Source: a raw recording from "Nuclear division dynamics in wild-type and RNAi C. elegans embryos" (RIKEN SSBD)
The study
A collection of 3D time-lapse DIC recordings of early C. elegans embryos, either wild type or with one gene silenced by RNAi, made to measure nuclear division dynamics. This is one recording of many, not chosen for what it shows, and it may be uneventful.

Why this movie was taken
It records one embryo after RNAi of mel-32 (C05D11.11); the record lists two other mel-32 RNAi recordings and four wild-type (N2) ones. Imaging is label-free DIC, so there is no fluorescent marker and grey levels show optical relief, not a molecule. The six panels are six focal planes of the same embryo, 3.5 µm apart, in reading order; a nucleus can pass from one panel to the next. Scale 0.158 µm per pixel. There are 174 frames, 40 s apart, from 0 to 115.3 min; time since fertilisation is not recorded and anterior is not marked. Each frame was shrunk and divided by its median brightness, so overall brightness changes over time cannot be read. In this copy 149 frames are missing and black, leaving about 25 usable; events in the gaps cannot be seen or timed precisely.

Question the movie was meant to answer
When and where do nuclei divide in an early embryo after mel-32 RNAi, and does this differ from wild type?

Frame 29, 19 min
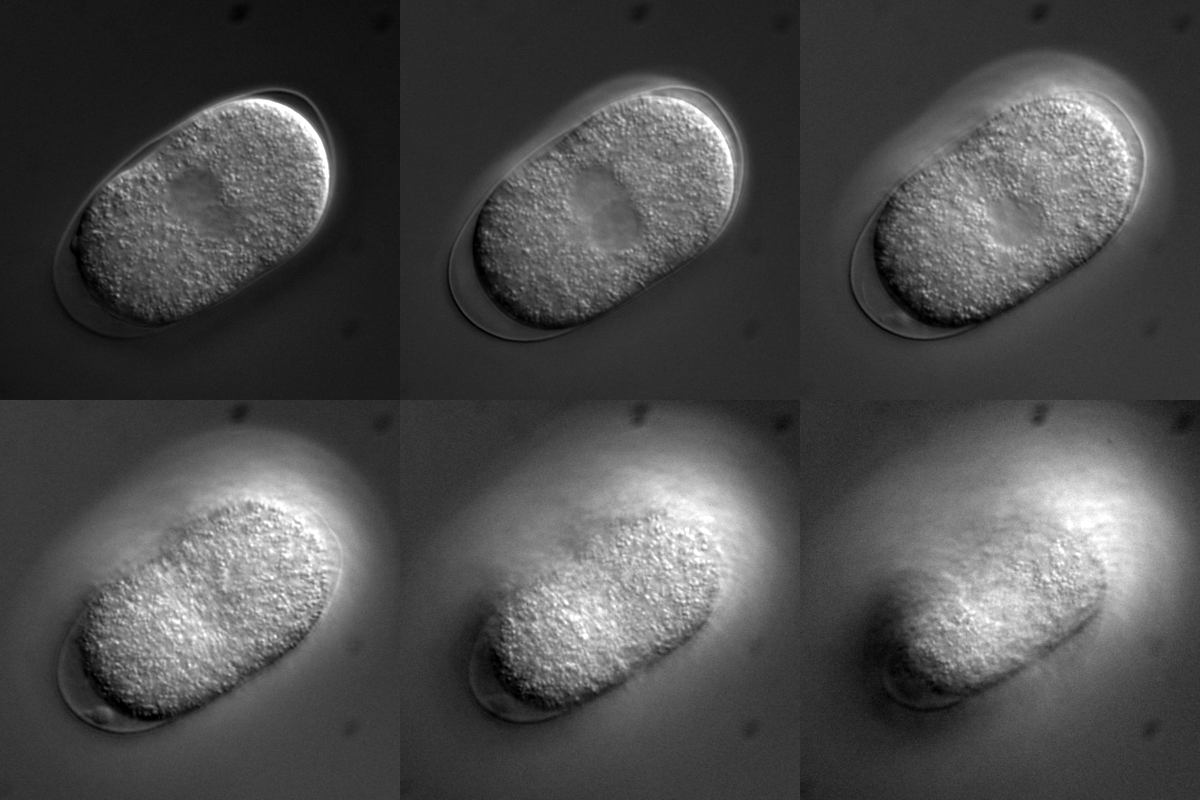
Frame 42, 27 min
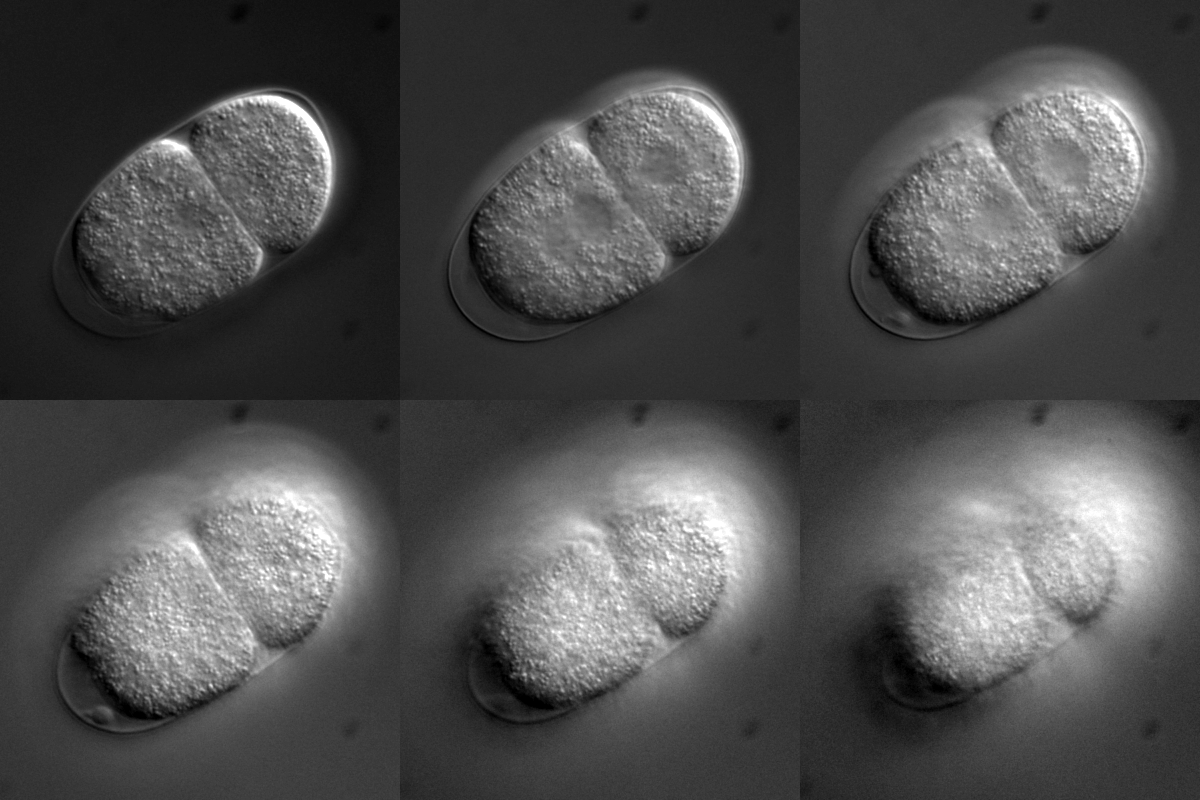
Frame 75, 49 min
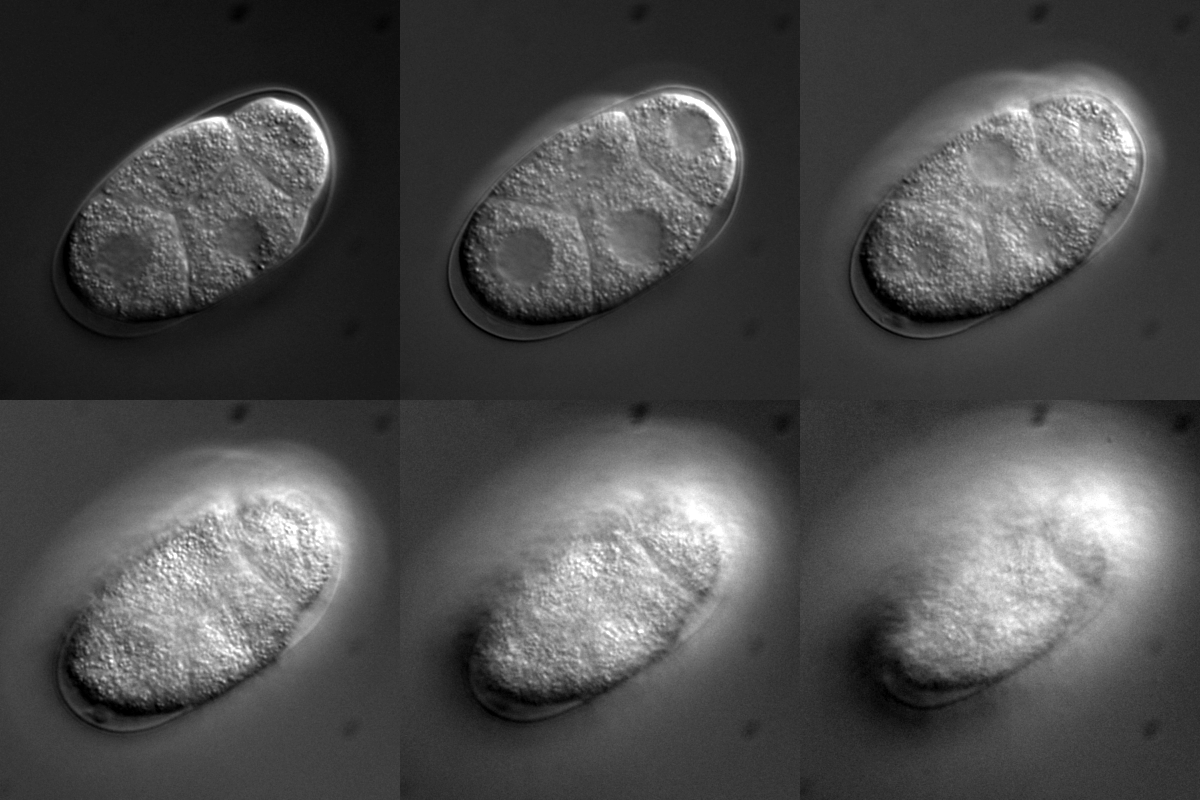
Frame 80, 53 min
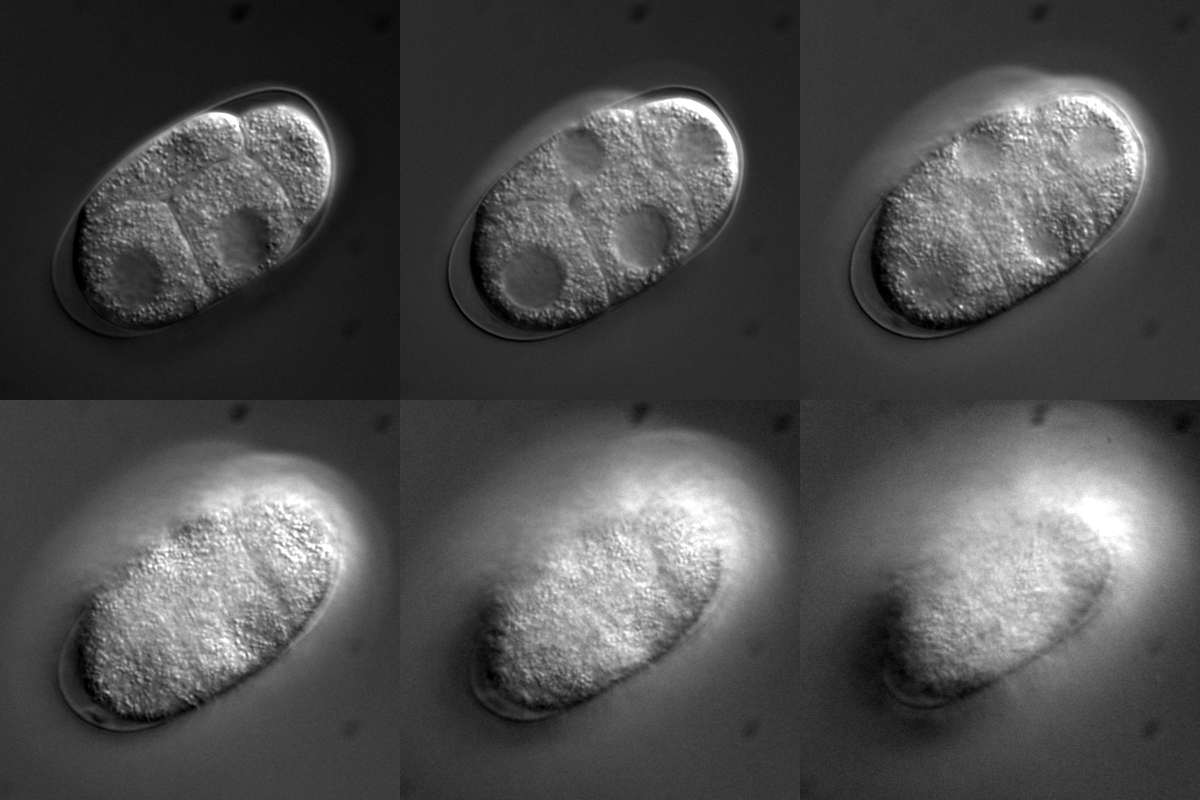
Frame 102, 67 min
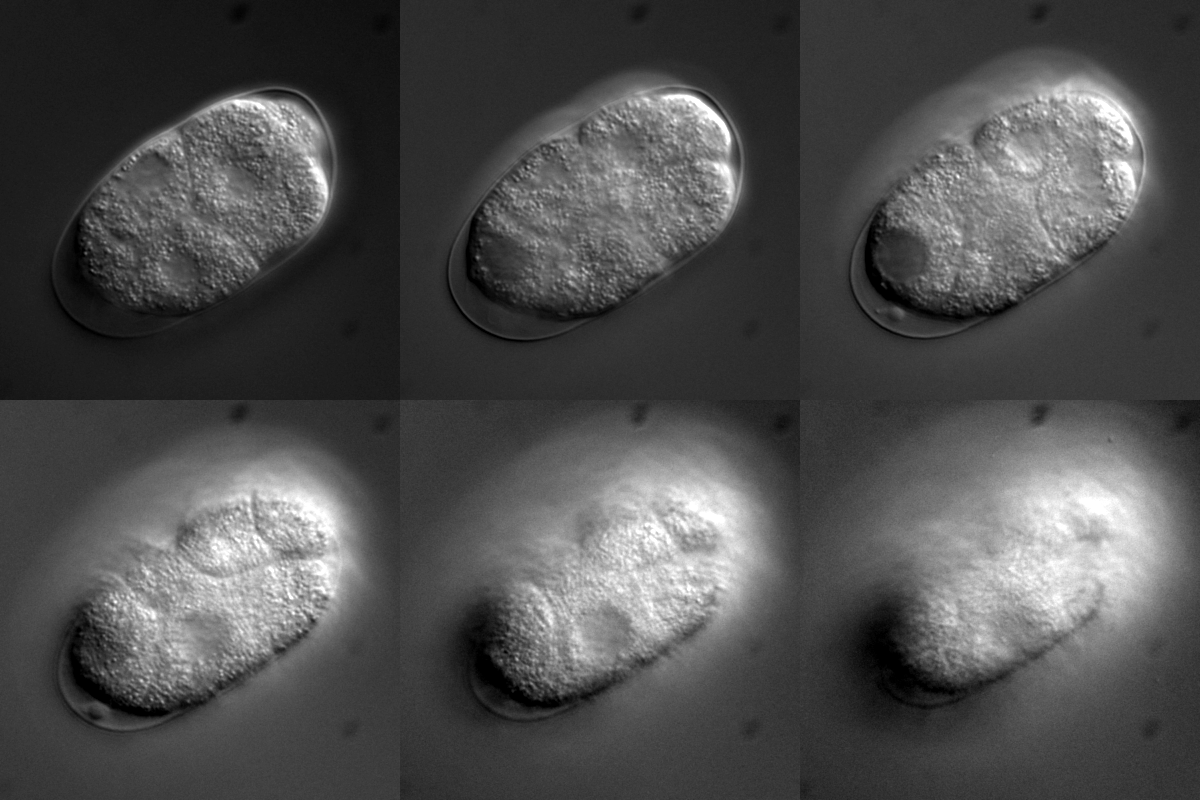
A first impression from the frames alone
Cell cycles run slower than in wild type, by a roughly similar factor in successive rounds. The notes put zygote envelope breakdown to four-AB-cell breakdown at about 55 min, against 41-43 min in three N2 recordings, which is about 1.3-fold longer. ABa and ABp are still intact at about 33 min, when N2 cells had broken down at 28-29 min. The next AB cycle is 18-25 min, against 16-18 min. The intervals are compatible with one uniform stretch, which a cooler stage would give; depletion of nucleotide precursors would be expected to lengthen S phase selectively and perhaps worsen as maternal pools run down. The sampling cannot separate these. A same-date mel-32 embryo was also slow and the third, from another date, may not have been, so date is confounded with RNAi.

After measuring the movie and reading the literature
One mel-32 RNAi embryo divides slowly
In this one worm embryo with the gene mel-32 silenced, early cell cycles took about 1.2 to 1.3 times as long as in three normal embryos; a second silenced embryo from the same day was mildly slow and a third is undecided, so temperature or filming date could explain it as well as the gene.

What would decide the cause cannot be run here. No wild-type or unrelated-RNAi embryo from the RNAi dates is listed, no stage temperature is recorded, and knock-down was not measured. What follows is about pace in one embryo.

Early worm embryos keep a strict timetable. In three of three wild-type embryos, counted from breakdown of the zygote's nuclear envelope, the smooth ABa and ABp nuclei give way to granular cytoplasm at about 28.7-30.3 minutes, and the four AB granddaughter nuclei fade at about 43-46.

The main mel-32 embryo lags. Its zygote envelope goes between 18.7 and 20.7 minutes on the movie clock. At 32-34 minutes after that, ABa and ABp are still round and large, with a texture of 0.19 and 0.17 where wild type reads 0.21-0.50. With changed settings they keep interphase values, though they then overlap one wild-type embryo, wt_030303, and at the smallest disc wt_030217. The four AB nuclei fade at 55.3-57.3 minutes, a ratio of 1.20-1.32, and the next AB round takes 22 minutes against 16.7-18, a ratio of 1.22-1.32. These matches were by eye and unblinded. Missing frames widen the limits but cannot produce an intact nucleus or lengthen that interval.

The repeat is weak. The embryo of the same date is mildly slow in the third AB round, 1.15-1.24. The embryo of the other date is undecided: by eye it looked late, but one texture test reads its ABa and ABp nuclei as already breaking down and others show no change. I therefore withdraw the idea that all three are slow.

A date or temperature effect is the simplest reading. Early cycles have a Q10 near 2.8 (PMC12394406), so about 2.4 °C would suffice, and both clearly slow embryos share a date. Against it, those two differ from each other. Loss of serine hydroxymethyltransferase (established knowledge for mel-32) remains possible. A selective lengthening of DNA synthesis that worsens with time is not supported: the ratio does not rise, nuclear size cannot separate the phases, and in the one mel-32 embryo where it is visible P1 follows AB at about the normal interval, unlike the germline delay reported under replication stress (PMC5058509).

No report of division timing after mel-32 RNAi was found. What remains is a real, modest slowing in this embryo with no assigned cause.

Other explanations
Mel-32 depletion slows cycles, about 35%. mel-32 encodes serine hydroxymethyltransferase (established knowledge). For: 2 of 3 RNAi embryos slow, 0 of 3 N2 slow; unequal degree suits variable knock-down. Against: the only embryo from another date is undecided, so no independent repeat.

Selective S-phase lengthening that worsens as maternal pools run down, under 10% and within the above: not supported. The ratio does not rise (1.23-1.32, then 1.22-1.32), within an error of about 0.1. Nuclear size at f42-f47 fits both a normal mitosis and a uniform stretch. In 040601_02 P1 divides at about the N2 interval after AB, without the exaggerated P1 delay reported for replication stress; the main movie has a gap there.

Embryo-to-embryo variation, maternal age or general RNAi ill health, about 7%.

Wrong frame interval or mis-staging, about 3%. Excerpting cannot make an intact nucleus at f80 or change the f115-f148 interval, but a mislabelled 40 s interval would.

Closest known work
Nearest opened: PMC5058509 (passages). Hydroxyurea and UV-C lengthen early C. elegans cycles, most in the germline cell. Same: longer early cycles. Differs: applied stress, not mel-32.
PMC12394406 (opened, passages): early cycles, including C. elegans, scale with temperature, Q10 about 2.8. Same: an overall change of pace. Differs: no RNAi. It also reports that interphase and M-phase scale differently with temperature in frog extract, so a uniform stretch is not a strict mark of cooling.
PMC2688753 (not opened, abstract): mammalian SHMT and thymidylate synthesis.
PMC4309120 (not opened): cycle duration and cell size in C. elegans.
No paper on division timing after mel-32 RNAi was found. What is left as new is only the timing of this embryo.

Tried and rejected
1. That all three mel-32 embryos are slow: dropped. 040601_02 at f51 (33.3 min on the clock, about 32-33 after zygote NEB) looks by eye like N2 at 28-29, but its texture is 0.39/0.25, like N2 after breakdown, while changed settings show no clear rise. Its ABxx nuclei at f68, about 44 min after zygote NEB, are intact by eye, which is within the N2 range.
2. Texture in 070612_02 at f67: ABa 0.27 is high but already 0.27/0.24 at f61-62, where the nucleus is plainly visible, so it is not decisive. Its hard bound to ABa/ABp NEB is only 30.0 min, no different from N2.
3. Texture of the zygote gave no clean step in all N2, so zygote NEB rests on the eye.
4. ABxx texture in wt_030303 was too noisy to use.
5. Nuclear size to separate phases: cannot tell.
6. P2 delay in main: not testable; the sheet could not be displayed.

